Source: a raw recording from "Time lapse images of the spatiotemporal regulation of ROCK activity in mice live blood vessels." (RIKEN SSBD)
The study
Subcutaneous arterioles of living mice were imaged by two-photon microscopy before and after focal laser ablation, used as a model of vasospasm. Sensors for ROCK, ERK, PKA or calcium were used, some with drugs.

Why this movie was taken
It is one of several ROCK-sensor recordings with hexamethonium (ganglionic nicotinic blocker; dose unknown, presumably given beforehand); others are control or fasudil. One optical plane, field 145 x 36 µm, 0.284 µm/pixel. Top: total sensor fluorescence (structure, not activity). Bottom: FRET/CFP ratio relative to baseline, blue 0.8, green 1.05, red 1.3 (higher = more ROCK activity); dim where signal is weak, grey where saturated. 37 frames, 5.01 s apart, 0-180 s. Frames 1-10 are baseline; 11-12 are black (no images). Ablation, not filmed, is inferred to fall in this pause; imaging resumes at frame 13 (59 s). The saved target, presumably the ablation site, is 45% across and 31% down the field. Many cell types carry the sensor. The ratio is uncalibrated, can drift, and is unreliable in burned tissue and flowing blood; focus or plane changes can shift it several percent. Channel identities are inferred. Spatially smoothed; no motion or focus correction.

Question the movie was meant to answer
With hexamethonium given, do vessel shape and the ROCK sensor ratio change after focal laser ablation, and if so where and when?

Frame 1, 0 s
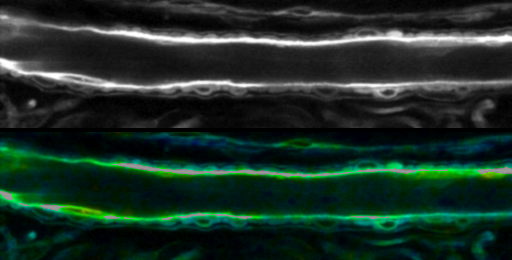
This is a small arteriole in living skin, cut lengthwise by the optical plane, with its lumen open at roughly 12 µm across. The thin, intensely fluorescent inner lining is probably endothelium. Just outside it, smooth muscle cells that wrap around the vessel are apparently cut crosswise, giving a row of small bumps and rings; the dark centres are probably nuclei that exclude the sensor. The slender cells farther out are probably adventitial or connective-tissue cells.

Smooth muscle sets the calibre of such a vessel. Calcium activates myosin light-chain kinase, while RhoA-activated ROCK inhibits myosin phosphatase, so contraction is sustained. Sympathetic nerves normally add tone. Hexamethonium blocks transmission through autonomic ganglia, so the experiment asks whether focal injury still triggers constriction and ROCK activation without that reflex route. Local mediators, and transmitter released directly from damaged nerve endings, could still act. The presumed target lies on one wall, near mid-length.

For now the vessel is uninjured and relaxed enough to stay open, with a gently curving, mostly smooth lining and no focal constriction. The readable lining sits near the middle of the ratio scale and the muscle layer somewhat lower, with no strong ROCK hotspot. Saturated stretches of lining give no reading, and differences between layers cannot be ranked as absolute ROCK activity.

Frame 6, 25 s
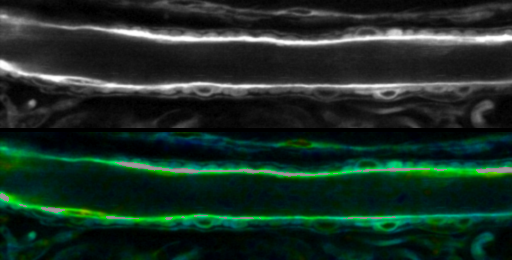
The uninjured arteriole stays open at about 12–13 µm, but its calibre wavers by roughly 1 µm: it widens within 5 s, narrows briefly along the whole visible length at 20 s, and has partly reopened by 25 s. Most of this comes from the wall opposite the presumed target, while the surrounding connective tissue holds still to within about 0.2 µm. Small swings of muscle tone, or pressure pulses sampled too sparsely to follow, are therefore likelier than tissue movement. Neither wall develops a local indentation, including around the presumed target, so there is no spontaneous spasm under hexamethonium over these 25 s. The same muscle cells remain recognizable beneath the lining.

Blood is probably flowing. At 20 s a fine dotted streak runs lengthwise through the lumen, as expected if a sensor-carrying blood cell or platelet swept past while successive lines were scanned.

The ROCK sensor ratio shows no sustained or spreading rise in the muscle layer or readable lining. Small patches vary from frame to frame, including a slender cell outside the vessel, but this is within baseline variation. A real injury response must exceed this movement and flicker.

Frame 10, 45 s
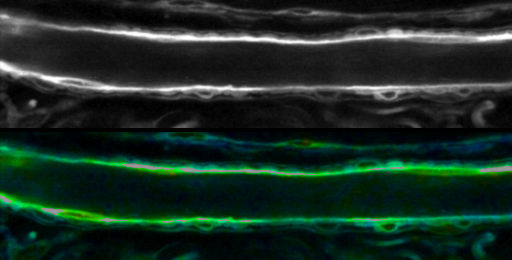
The uninjured arteriole remains open and unconstricted through the last image before the pause. If anything, its lumen is slightly wider than at 25 s, by less than about 1 µm near mid-length. Most of this comes from one wall, opposite the presumed target: its lining sits a little farther out and the muscle cell profiles beneath it look flatter, while the surrounding connective-tissue cells hardly move. A small relaxation or a pressure-driven stretch of the smooth muscle would do this. So would a slight change of plane through a curved wall, and the wavering between frames does not separate them. There is no sign of spontaneous vasospasm.

The ROCK sensor ratio shows no lasting rise in the muscle layer, including near the presumed target. Slightly higher patches along the lining shift or fade, often beside saturated stretches, and are not convincing ROCK activation. The vessel therefore enters the pause in a nearly steady state, so constriction afterward should exceed this submicron wall movement.

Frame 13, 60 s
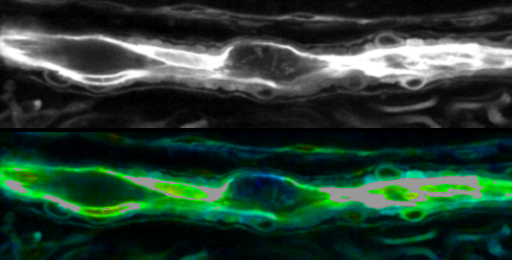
Within the unfilmed pause, the arteriole has gone into strong, uneven constriction, so hexamethonium has not prevented an injury response. The lumen is pinched nearly shut beside the presumed target and along most of the length to one side. Two pockets stay open, one of them just beside the target, giving a beaded vessel. Smooth muscle probably shortened around the vessel: its cell profiles bulge more roundly, and the lining is gathered into bright folds. The spasm has also dragged the wall lengthwise: recognizable muscle cells lie about 4–7 µm nearer the long folded segment than at 45 s, while the connective tissue has followed by only 1–3 µm. A plane shift could exaggerate the closure, but not easily explain all of this. Constriction reaches tens of micrometres from the target, perhaps through calcium entry, local mediators or direct nerve-ending release.

The drag has probably carried the injured stretch into the wall of the target pocket, where the lining is dim and reads low; burned muscle there may be unable to close. The pocket holds small fluorescent fragments, possibly damaged lining, platelets or trapped blood cells. Readable muscle elsewhere shows no clear ROCK rise, while much of the folded lining is saturated. ROCK involvement this early is unresolved; in depolarized rat tail artery the first, fast phase depends on calcium and ROCK supports the sustained phase [PMC11959149].

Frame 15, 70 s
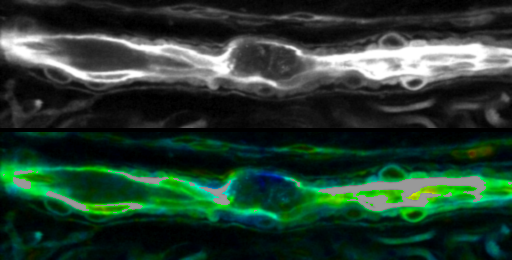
The arteriole remains in strong, uneven spasm 10 s after imaging resumed. The folded segment on one side of the target stays nearly shut, and its smooth muscle profiles stay rounded, so contraction is being held rather than released as a brief twitch. The pocket beside the target becomes shorter and blunter: its tapered end toward the folded segment has closed up, probably as muscle there keeps shortening. Bright granules now dot its lining and interior, which could be adherent platelets or injured endothelial debris, but the sensor cannot identify them.

On the other side, the larger pocket stays open at about 9–10 µm. The closed stretch between the pockets now shows separated strands of lining with a dimmer interior, either slight loosening or a small plane change.

The clearest sensor rise is outside the vessel. A connective-tissue cell lying along the folded segment, roughly 65 µm from the target, goes from about 0.90 at 60 s to 0.97 at 65 s and 1.09 now without becoming brighter, far beyond its baseline flicker. It may be responding to a spreading injury signal, although a ratio change alone does not prove ROCK activation. Readable muscle still does not rise clearly: the highest profile, beside the folds, is only 2–3% above baseline. The higher patch among the folds borders saturated lining, so sustained contraction here cannot yet be tied to ROCK.

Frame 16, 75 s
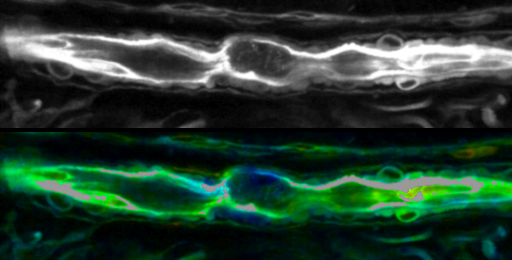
The spasm is being redistributed along the arteriole: muscle tightens at the larger pocket's far end and yields at its near end. Both ends of the open lumen move about 15 µm toward the target within 5 s, so the pocket shifts bodily at a nearly unchanged length of about 25 µm. Only a short, tight neck now separates it from the target pocket, and lining at its far end has thickened into folds. Trapped plasma squeezed along the vessel would do this.

Beyond the target pocket, part of the segment that seemed to be holding its contraction now has a lumen about 5–7 µm wide, though its distal portion remains folded. Several muscle profiles stay recognizable, so a plane change is unlikely to explain everything. Plasma displaced from tighter stretches or local muscle relaxation could open it. The wall there also begins to slide back toward the larger pocket, by about 0.5–2 µm.

The target pocket stays open, with granules inside. On the wall facing the target, muscle reads lower than at 60 s, about 0.90 against 0.97, and the target-side lining at the neck starts to fall too. Heat damage could do this as easily as falling ROCK activity. The connective-tissue cell beyond stays high near 1.09. Muscle elsewhere shows no clear rise, and the higher patch in the remaining folds still borders saturated lining.

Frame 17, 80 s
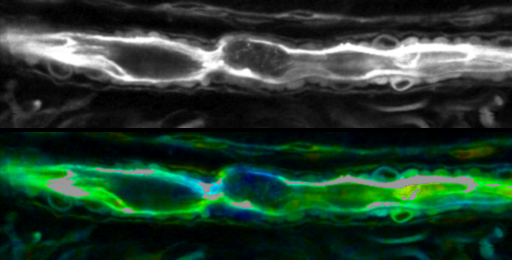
The spasm tightens at the neck while the larger pocket is squeezed rounder. The neck beside the target pocket has thickened into a plug about 5 µm long, and the pocket's near end draws back from it by about 2 µm. Its far end stays within about 1 µm of where it was, still closed off by folded lining. In between, the pocket widens by about 1–2 µm to roughly 9 µm. Smooth muscle is therefore probably shortening mainly at the neck, and the pocket's middle takes up the displaced plasma, which supports redistribution of trapped fluid.

The spasm's lengthwise drag is also unwinding. Muscle at the neck and beyond the target slides another 1–2 µm toward the larger pocket, while the nearest connective tissue follows by only about 0.4 µm. The target pocket narrows by up to about 1 µm, and the reopened segment beyond it stays open, its bulging wall flattening slightly.

Readable muscle away from the injury still shows no clear rise in ROCK ratio, and the higher patch in the distal folds remains weak evidence beside saturated lining. The target-side lining near the neck reads lower over a longer stretch, as does muscle on the opposite wall of the target pocket, possibly from injury or movement rather than ROCK inactivation. The connective-tissue cell farther along stays high.

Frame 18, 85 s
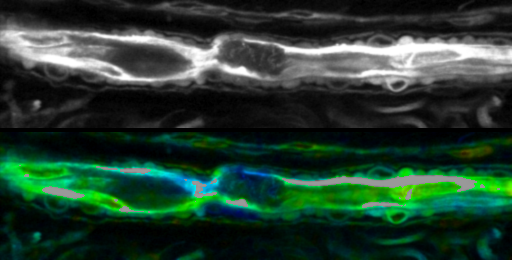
The spasm persists, with slight loosening at the larger pocket's far end: the dense folds there thin into more separate strands around a narrow lens-shaped gap, although the open lumen recovers only about 1 µm. Either the folded endothelium is being rearranged as muscle tension shifts, or a different plane is cutting through the folds. The neck beside the target still tightens, lengthening from about 5 to 8 µm and shortening the larger pocket.

Muscle at the neck and beyond the target has slid another 1.5 µm toward the larger pocket, continuing the recoil from the lengthwise drag first seen at 60 s. The larger pocket's far wall moves only about 0.3 µm and the connective tissue beside it hardly at all, but connective tissue under the distal segment is carried along by about 1.3 µm. Uneven contraction is therefore probably pulling the wall and its attachments together. The segment beyond the target pocket narrows slightly and its interior looks hazier. In the target pocket, granules now form curved strands, possibly platelets or lining debris gathering.

Readable muscle away from the injury still shows no ROCK rise, and the higher patch in the distal folds has faded toward mid-scale. The low stretch of target-side lining now reaches about 20 µm from the neck into the larger pocket.

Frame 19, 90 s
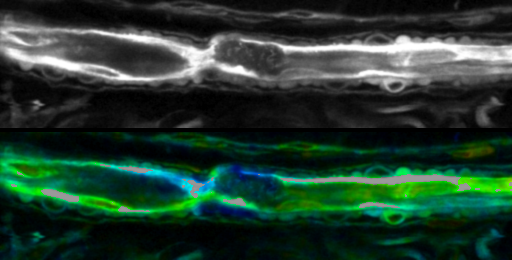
The larger pocket is reopening at its far end: its dark lumen has lengthened by roughly 10 µm away from the target as the folded lining parts and settles along both walls. The muscle profiles beneath are the same cells with nearly the same rounded shape, and the vessel's outer width barely changes. Trapped plasma is therefore probably pushing the endothelial folds apart, with little muscle relaxation, although a small tilt of the plane could contribute. A split strand of lining still lies along one wall.

The neck beside the target stays shut at about 8 µm long, so the spasm persists there. The target pocket and its granules hardly change. The muscle and lining slide another 0.5–1 µm toward the larger pocket, and connective tissue under the distal segment follows by about as much, while that beside the larger pocket holds still. The recoil along the vessel is thus slowing and local. Folds in the distal segment beyond the target pocket are less distinct as its lumen opens into a haze.

Readable muscle away from the injury still shows no ROCK rise. Slightly higher spots inside the far folds and the hazy lumen are too weak to count as activation. The target-side lining near the neck keeps sinking, to about 0.9, while the opposite lining holds near 1.0; this one-sided fall is unlikely to be whole-field drift.

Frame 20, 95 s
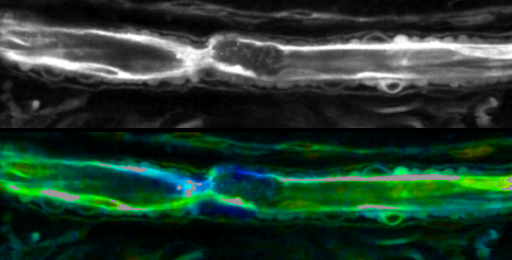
The spasm next to the target holds and probably tightens a little. The closed neck lengthens from about 8 to 9 µm as the larger pocket's near end fills with folded lining. Smooth muscle shortening there is the likeliest cause, though some connective-tissue cells change profile, so a small plane change may contribute. The slide toward the larger pocket continues by about 0.5–1 µm at the neck and beyond, and connective tissue under the distal segment follows by only about 0.4 µm, less than in the two previous steps. Uneven pull in the wall therefore still explains it best.

Beyond the target pocket, the distal lining continues to unfold, and a hazy lumen now spans about 7 µm much farther along the vessel. Because the muscle profiles there stay rounded, passive spreading or a plane change explains this better than relaxation alone. The target pocket keeps its width, but its curved granule strands break into scattered specks, so they show no growing platelet plug.

Readable muscle away from the injury still shows no ROCK rise. The distal folds read slightly higher, but beside saturated lining this is not convincing activation. Muscle on the wall facing the target has sunk to about 0.85, near the bottom of the readable scale; damage is the simplest reading.

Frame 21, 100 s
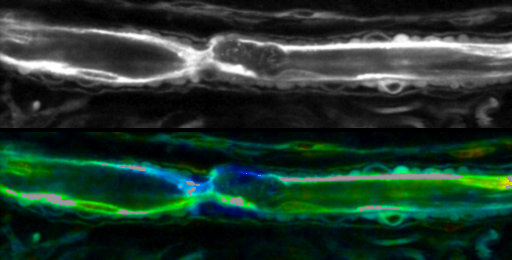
The arteriole now relaxes or is stretched at the far end of the larger pocket, while the spasm beside the target holds. The lumen there widens by about 1–2 µm as one wall bows outward: the lining, the muscle profiles beneath it and the thin adventitial layer shift outward by roughly 1 µm, while a bright connective-tissue cell nearby moves only about 0.3 µm. The muscle profiles flatten slightly, and the split lining strand is pressed closer to the wall. Unlike at 90 s, the wall itself is moving, so plasma parting the folds is no longer enough; smooth muscle is probably yielding to pressure or losing tension, though a small plane change may add to it.

The neck stays shut at about 8–9 µm, and the lengthwise slide has largely stopped. The target pocket still holds scattered granules, without clear plug growth.

ROCK ratio shows no clear change in readable muscle, including in the widening wall, so this loosening cannot be tied to ROCK inactivation.

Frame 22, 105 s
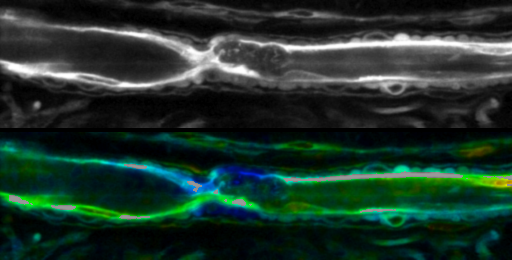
The larger pocket is reopening toward its resting calibre while the spasm at the neck holds. One wall bows outward by about another 1 µm: lining, muscle profiles and split strand move together, the adventitial layer moves less, and a nearby connective-tissue cell hardly moves. The opposite wall shifts outward by about 0.7 µm, and the folds left at the pocket's far end have largely opened out. Much of the pocket is now about 12–13 µm wide, still 1–2 µm short of its own width before injury. The distal segment widens as well, by roughly 0.5–1 µm to about 8–9 µm. Smooth muscle in both is no longer holding the vessel tightly constricted; blood pressure, with falling tone, probably stretches it.

The neck remains about 8 µm long but shifts with the target pocket by roughly 1 µm away from the larger pocket, so the earlier slide now reverses. Pressure behind the closed neck could explain both reopening and slide, although flow direction is unknown. The target pocket still shows no clear plug growth.

Readable muscle away from the injury shows no clear ROCK change. Smeared lining at the far end probably reflects movement or an oblique cut, so its ratio there is unreliable.

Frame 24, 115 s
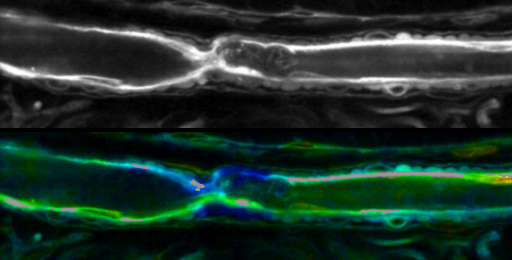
The closed neck still holds while the larger pocket keeps yielding to pressure. One wall bows outward by up to about another 0.5–0.8 µm, its muscle profiles flatten slightly, and a nearby connective-tissue cell stays put. The pocket is now about 12.5–14 µm wide, within about 2 µm of its width before injury, and the hazy folds at its far end have cleared. The distal segment has also opened to about 8–9 µm. Wide spasm has given way to recovery, while contraction stays focal beside the injury.

The split lining strand, joined to the wall at both ends at 105 s, now has a blunt, apparently free end on the side nearer the target. The endothelium may have torn or peeled there, though the plane could simply be leaving the fold.

The granular mass in the target pocket extends about 2 µm away from the neck, farther than the wall's slide of roughly 0.5–1 µm. Its contents are probably being pushed or spreading into the open distal lumen; without more granules, plug growth is unproven. Farther along, the distal folds smooth out.

Readable muscle away from the injury shows no clear ROCK rise, and the higher patch in the distal lining shrinks as the folds flatten, suggesting that geometry contributed to it. Target-side lining stays near 0.9 for about 20 µm into the larger pocket, against about 1.0 on the other wall.

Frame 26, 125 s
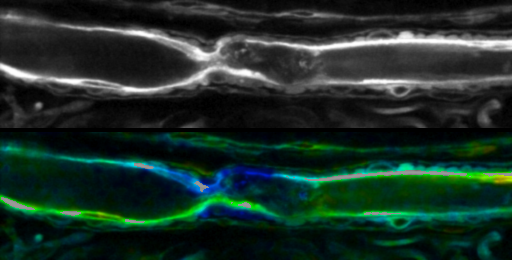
The contents of the target pocket are being driven away from the neck, which suggests that plasma pressure is starting to get past the tightest part of the spasm. The granular mass's leading edge advances about 2–3 µm, then about 5 µm, leaving a darker, more open interior behind it. The wall facing the target yields, widening that end of the pocket from about 7 to 10–11 µm and flattening the lining fold just ahead of the mass. At the neck, the two linings remain close, but a dim seam now separates part of them. The larger pocket has just regained its width before injury, about 13.5–14.5 µm. A small leak from it would explain these changes, with granules swept along rather than building a stable plug, though flow is not directly visible and a plane change could contribute.

The split strand again joins the wall at both ends, so its apparent tear at 115 s was probably a plane effect.

Readable muscle away from the injury shows no clear ROCK rise. The mildly high lining patch disappears with its fold, and low ratios around the target remain unreliable.

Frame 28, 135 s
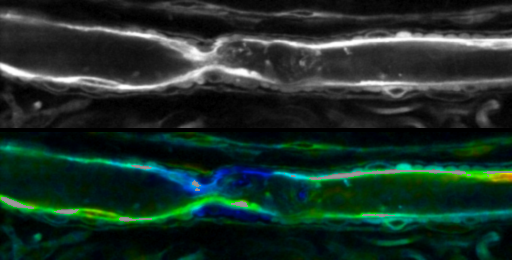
The larger pocket now recoils slightly while particles appear on both sides of the neck, which supports a leak releasing some of its pressure. The wall that had been bowing outward since 100 s moves back inward by roughly 0.8 µm in two similar steps. The neck and nearby muscle profiles slide about 1–1.5 µm back toward the larger pocket, while nearby connective-tissue cells move much less. Renewed muscle tone or a plane change could also contribute.

A faint oblique streak near the neck at 130 s and scattered specks at 135 s suggest that blood cells or platelets are moving in the larger pocket. Beyond the target, specks appear ahead of the granular mass and one fragment lies against the lining, probably shed from it or carried through. The mass itself stops advancing, so washout is at most partial. The linings at the neck stay close, with a dim seam between them: focal spasm persists.

Readable muscle shows no clear ROCK rise, and low ratios around the target remain unreliable.

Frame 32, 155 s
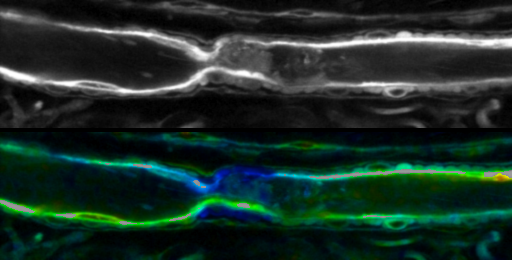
A plug now appears to be forming just past the neck, inside the target pocket. Between 140 and 145 s, scattered granules and dark space give way to a fine-textured, nearly even mass with a sharp edge facing the open lumen. By 155 s it is slightly brighter; its edge is little more than 1 µm farther along, and most of that is the neck sliding the same way. The mass therefore fills in more than it advances. Packed platelets caught on injured lining are the likeliest cause, although nothing here identifies them and an oblique cut through the pocket wall could contribute. This weakens the washout idea at 125–135 s. The older granules just ahead hold nearly in place, so they are probably tethered.

Streaks run lengthwise on both sides of the plug, clearest at 145–150 s, as moving blood cells or platelets would leave. The seam at the neck also looks slightly wider, so the spasm is probably easing there and the block may be incomplete. The larger pocket's wall bows out again by about 1 µm, mostly by 140 s, while the surrounding tissue holds still. At up to 15 µm the pocket now slightly exceeds its width before injury, as pressure behind a partial block would cause.

Readable muscle away from the injury shows no clear ROCK rise, and the plug's low ratio is unreliable.

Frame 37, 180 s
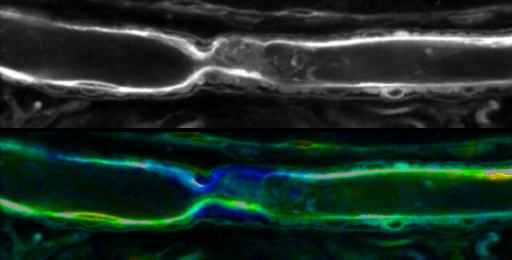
The arteriole ends the recording in a near-standoff: spasm persists at the neck and the probable platelet plug stays in the target pocket without clear growth. Behind them the larger pocket swells until 170 s, to about 14.5–16 µm or 1–2 µm beyond its width before injury, then gives back about 0.5–1.5 µm by 180 s. Pressure probably builds behind the partial block and then escapes: the narrowing coincides with a burst of movement in the lumen. The distal segment is about 10–12 µm wide, roughly a tenth below its earlier calibre.

The plug's edge now sits about 1.5–2 µm back toward the neck, but the neck and muscle profiles slide about 1 µm the same way, mostly after 175 s, so little retreat or compaction is certain. Granules beyond it shift slightly farther yet stay clustered, consistent with tethering. The seam at the neck remains open without widening decisively. Compact specks at 160–170 s give way to lengthwise streaks on both sides at 175 s, then few particles at 180 s, so flow probably surges and slows, though leakage through the plug is unproven.

Readable muscle away from the injury shows no clear ROCK rise, and the connective-tissue cell that rose early has fallen most of the way back. Under hexamethonium, injury thus produced rapid spasm that became focal within two minutes. This movie cannot exclude ROCK involvement, especially where lining saturated or tissue burned.

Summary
Smooth muscle sets an arteriole's calibre: calcium drives contraction, and ROCK sustains it by inhibiting myosin phosphatase [PMC11959149]. Before injury this arteriole was about 12–13 µm wide, wavering by about 1 µm. By 60 s it was in strong, uneven spasm reaching tens of micrometres from the target, with rounded muscle profiles, a folded lining, and its wall dragged 4–7 µm lengthwise. At 75 s a trapped pocket of plasma shifted 15 µm toward the target. From 75 to 100 s the folds loosened and most of the lengthwise drag recoiled, while a neck about 8 µm long stayed shut. The larger pocket regained its earlier calibre by about 125 s and swelled 1–2 µm beyond it by 170 s, probably from pressure behind a partial block. Between 140 and 155 s a denser mass, probably platelets, filled part of the target pocket. At 180 s the neck was narrowed but not fully sealed in this plane, the distal segment was about 10–12 µm wide, and streaks suggested intermittent flow.

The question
For shape the answer is clear: under presumed hexamethonium the vessel was constricted at the first image (60 s), remained widely constricted at 70 s, and was tightly narrowed only near the target from about 115 s. For the ratio, most distant readable muscle stayed within a few percent of baseline; some distal profiles rose about 2–5% at 65–85 s and sank to or below baseline by 115 s, no more than focus or spillover could cause. Three places changed more. A connective-tissue cell about 65 µm from the target rose from 0.90 to 1.09 between 60 and 70 s, held until about 120 s and then declined. Muscle facing the target fell from 0.97 to about 0.85 between 60 and 95 s. Target-side lining also fell, from the neck outward. Whether these report ROCK is unresolved. In a control recording from this set the vessel was also shut at 60–90 s and had reopened by 105 s, so hexamethonium plainly does not abolish the spasm; one vessel cannot show a smaller effect.

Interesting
1. The wide spasm eased within about a minute while the neck held. Distant muscle may answer a brief spreading signal, and muscle beside the burn sustained calcium entry or damage-induced stiffening. Confidence is moderate for the pattern (a second hexamethonium vessel also kept a late narrowing by the target) and low for the cause. Calcium imaging along the vessel, with gap-junction block, would test this.
2. Cells outside the vessel rose in ratio here and, after ablation, in one control and one fasudil recording. A response that persists with a ROCK inhibitor may be incompletely blocked or not purely ROCK. The rise is clear, its meaning uncertain. A phosphorylation-dead sensor would separate these.
3. From about 75 s, target-side lining fell to about 0.9 over 20 µm of the larger pocket and kept spreading, while the opposite lining held near 1.0. A similar late one-sided fall appears in the second hexamethonium vessel. Endothelial ROCK may fall on the injured side, or spreading damage or sensor loss may lower the ratio. Volume imaging and a viability dye would help.
4. A platelet plug may take over from spasm in limiting blood loss or flow. Confidence is moderate: in a fasudil recording a lobed, low-ratio aggregate grew at the ablation site among similar low-ratio particles in the blood. Labelled platelets, a plasma dye and platelet depletion would test identity, leakage and flow.

